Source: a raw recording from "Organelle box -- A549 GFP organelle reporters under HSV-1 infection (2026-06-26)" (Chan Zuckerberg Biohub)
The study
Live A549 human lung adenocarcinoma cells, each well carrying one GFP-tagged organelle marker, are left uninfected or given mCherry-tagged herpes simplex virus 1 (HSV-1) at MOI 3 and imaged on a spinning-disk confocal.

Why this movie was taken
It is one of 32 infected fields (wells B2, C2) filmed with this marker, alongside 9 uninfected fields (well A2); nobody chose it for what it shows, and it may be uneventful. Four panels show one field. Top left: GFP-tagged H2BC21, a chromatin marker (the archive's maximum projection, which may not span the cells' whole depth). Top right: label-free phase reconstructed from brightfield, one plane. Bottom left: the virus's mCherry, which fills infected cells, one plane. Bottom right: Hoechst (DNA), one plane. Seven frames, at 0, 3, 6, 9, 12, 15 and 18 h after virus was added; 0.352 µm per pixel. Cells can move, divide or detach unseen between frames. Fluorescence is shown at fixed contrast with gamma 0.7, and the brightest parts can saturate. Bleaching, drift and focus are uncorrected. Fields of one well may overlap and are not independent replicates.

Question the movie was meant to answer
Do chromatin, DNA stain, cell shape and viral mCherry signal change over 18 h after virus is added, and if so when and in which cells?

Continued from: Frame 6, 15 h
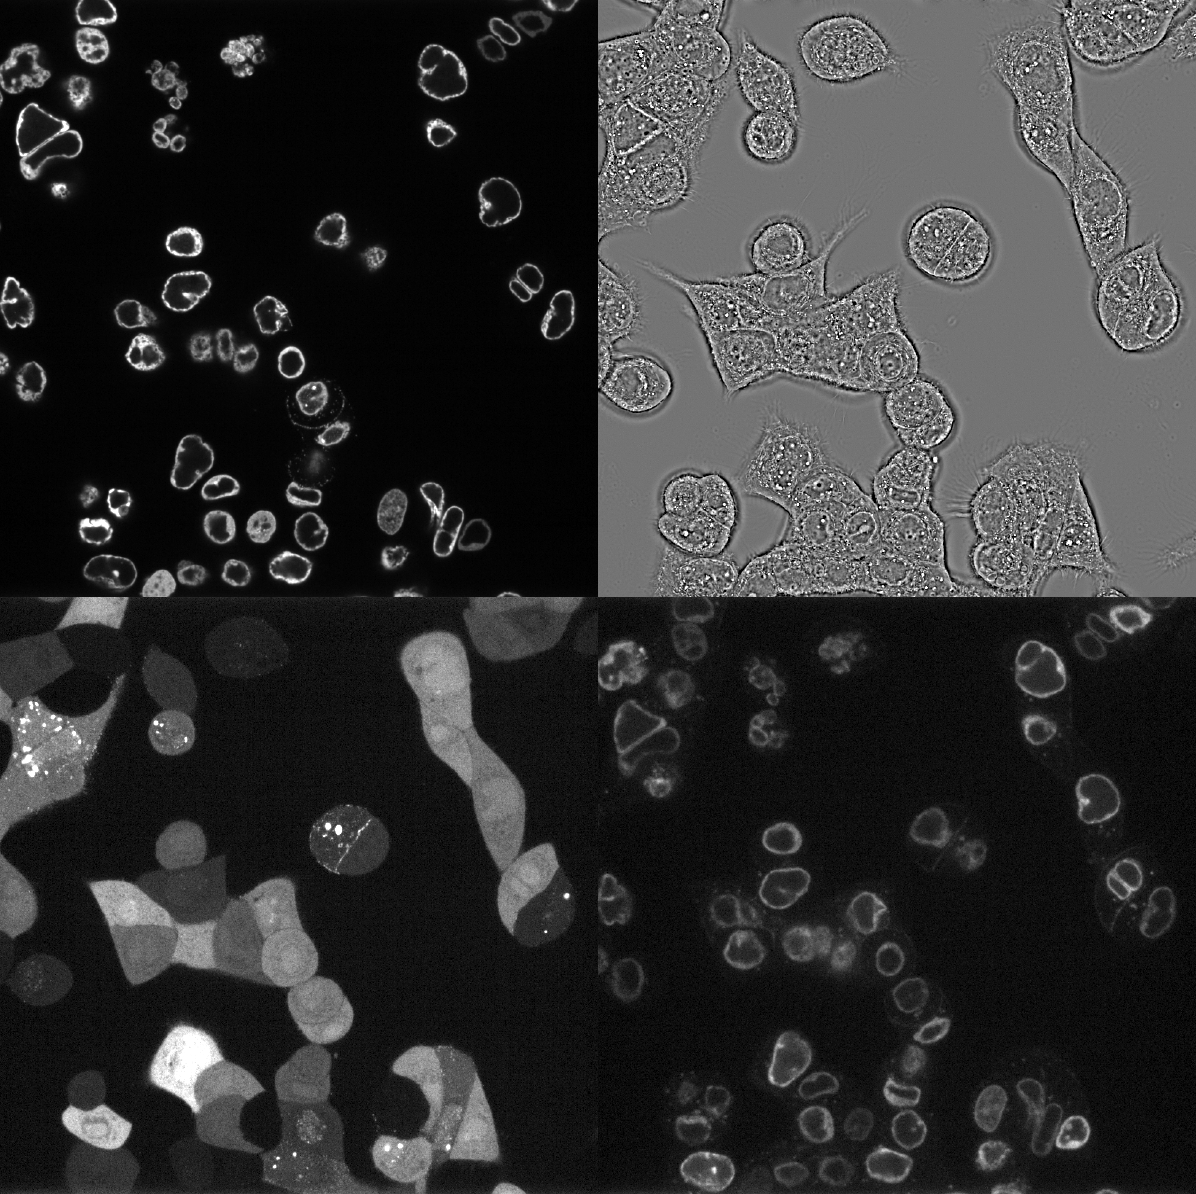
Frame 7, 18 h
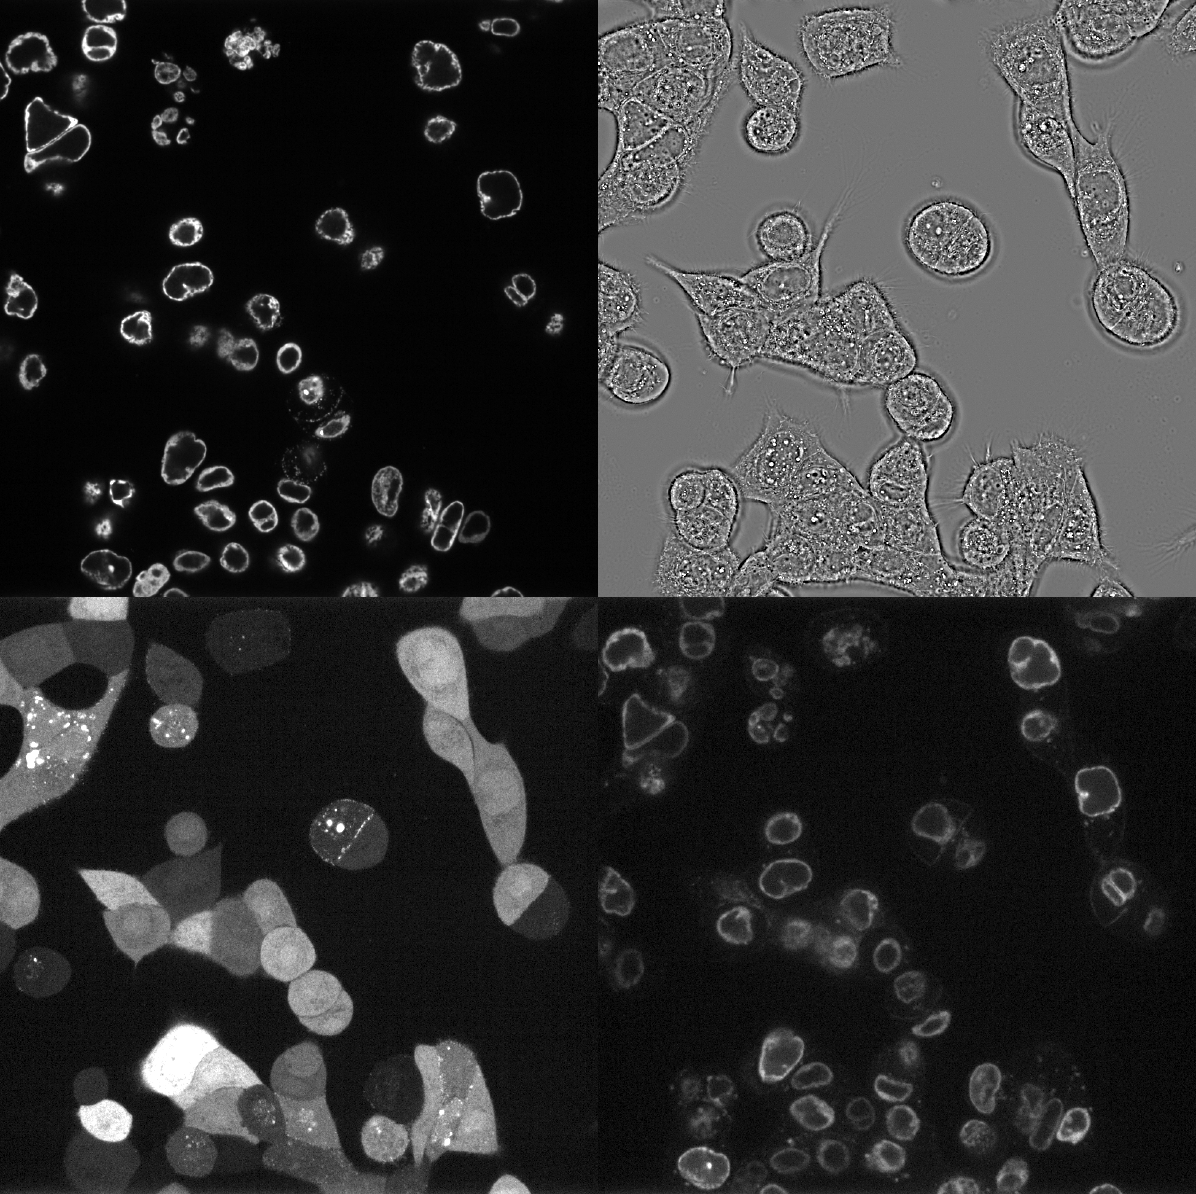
The last holdouts are now succumbing, so what looked like possible resistance at 15 h was, for several cells, probably delay. The textured nucleus left in the lower central cluster now holds two large cavities separated by a chromatin bridge, and moderate mCherry has appeared in its cell. In the lower right cluster, the other holdout is only partly cleared: H2B and Hoechst are gathering at its edge with strands still inside, and its mCherry is faint. At the lower left, another textured nucleus has opened several H2B holes with little or no mCherry, resembling the early multi-holed stage of the first infected cells. Late entry, second-round virus or slow viral gene activation could each explain the lag. The upper-left cell that hollowed at 9 h still shows no mCherry, so the reporter does not mark every altered nucleus.

In the older infections, mCherry mostly holds or rises and some cells contract further, narrowing the central cluster. The large upper-right nucleus now has a more ragged H2B rim. In the right-hand rounded pair, the dim cell's chromatin has shrunk to a small clump, and the bright rounded cell at the lower left shows a similar loss, suggesting nuclear collapse, although tilt or depth could contribute.

The evenly labelled pair still shows a curved internal border, weakening my fusion suggestion. Most cells remain attached with their mCherry retained, so widespread lysis has not begun by 18 h.

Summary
HSV-1 turns these nuclei into sites for viral transcription and DNA replication. As replication compartments presumably grow, they displace host chromatin toward the nuclear edge; in Vero and B cells, labelled compartments were seen merging as chromatin moved outward (PMC6832731). At 0 h, H2B and Hoechst fill textured interphase nuclei, and mCherry is at background. At 3 h, faint mCherry and hollowed or rim-like chromatin appear together in two cells. By 6 h about a dozen cells express detectable mCherry, most with large chromatin-free voids, while the sheet has retracted. By 9 h just over half the nuclei are cleared, including some with faint or no mCherry. From 12 to 15 h more nuclei hollow, several cavities consolidate and expression rises. By 18 h late cells in the lower clusters are clearing, and at least one older infected cell's chromatin has shrunk to a clump. Timing differs between neighbours, perhaps through viral dose, cell state or second-round infection. Many cells have rounded or contracted, but most remain attached and retain mCherry, so widespread lysis is not seen.

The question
The movie largely answers this. Chromatin and DNA stain clearly change together: from 3 h in two cells, in many by 6 h, in just over half by 9 h and in late cells by 18 h. In two uninfected fields, at most two nuclei per frame looked hollow and cells kept dividing to 18 h, so clearance belongs to the infected wells. Overall Hoechst brightness is no guide, because it fell to a similar level without virus. mCherry also starts at 3 h and rises through 15 to 18 h, but its brightness does not reliably rank how far a nucleus has cleared, and one upper-left nucleus hollows by 9 h with no mCherry even at 18 h. Shape changes are strong by 6 h. Uninfected cells spread over the same time, while this field and two other infected ones retracted, so infection is the likely cause of the general retraction, though not proven for each mCherry-negative cell. Three-hour gaps, moving cells and single focal planes limit cell-by-cell ordering, and no marker identifies replication compartments directly. The 0, 6, 9 and 18 h frames show most of this.

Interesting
1. Cleared interiors stay Hoechst-poor, although viral DNA should accumulate there. Viral DNA may be too sparse beside host DNA, or take up dye poorly. The dimness is clear, the cause uncertain. Label new DNA with EdU and stain ICP8, with and without a viral polymerase inhibitor.

2. The cells near the top with fragmented chromatin have several small bodies, some ring-like from 12 h. Micronuclei may undergo clearance separately, or these may be apoptotic or simply hollow bodies. Confidence is low. Stain lamin, ICP8 and cleaved caspase-3, and film faster from mitosis.

3. From 12 h, with a few specks at 9 h, H2B puncta form arcs well outside the nucleus in the rounded pair below the central cluster, following a cell's outline; a second, fainter ring lies just below at 15 and 18 h. Neither was seen at 18 h in the uninfected field or sister infected field examined. Histone or chromatin might have escaped the nucleus and reached the surface, but debris or bleed-through is possible. I am fairly sure of the ring, not its identity. Image z-stacks with membrane and DNA markers, and stain endogenous H2B in infected and uninfected cells.

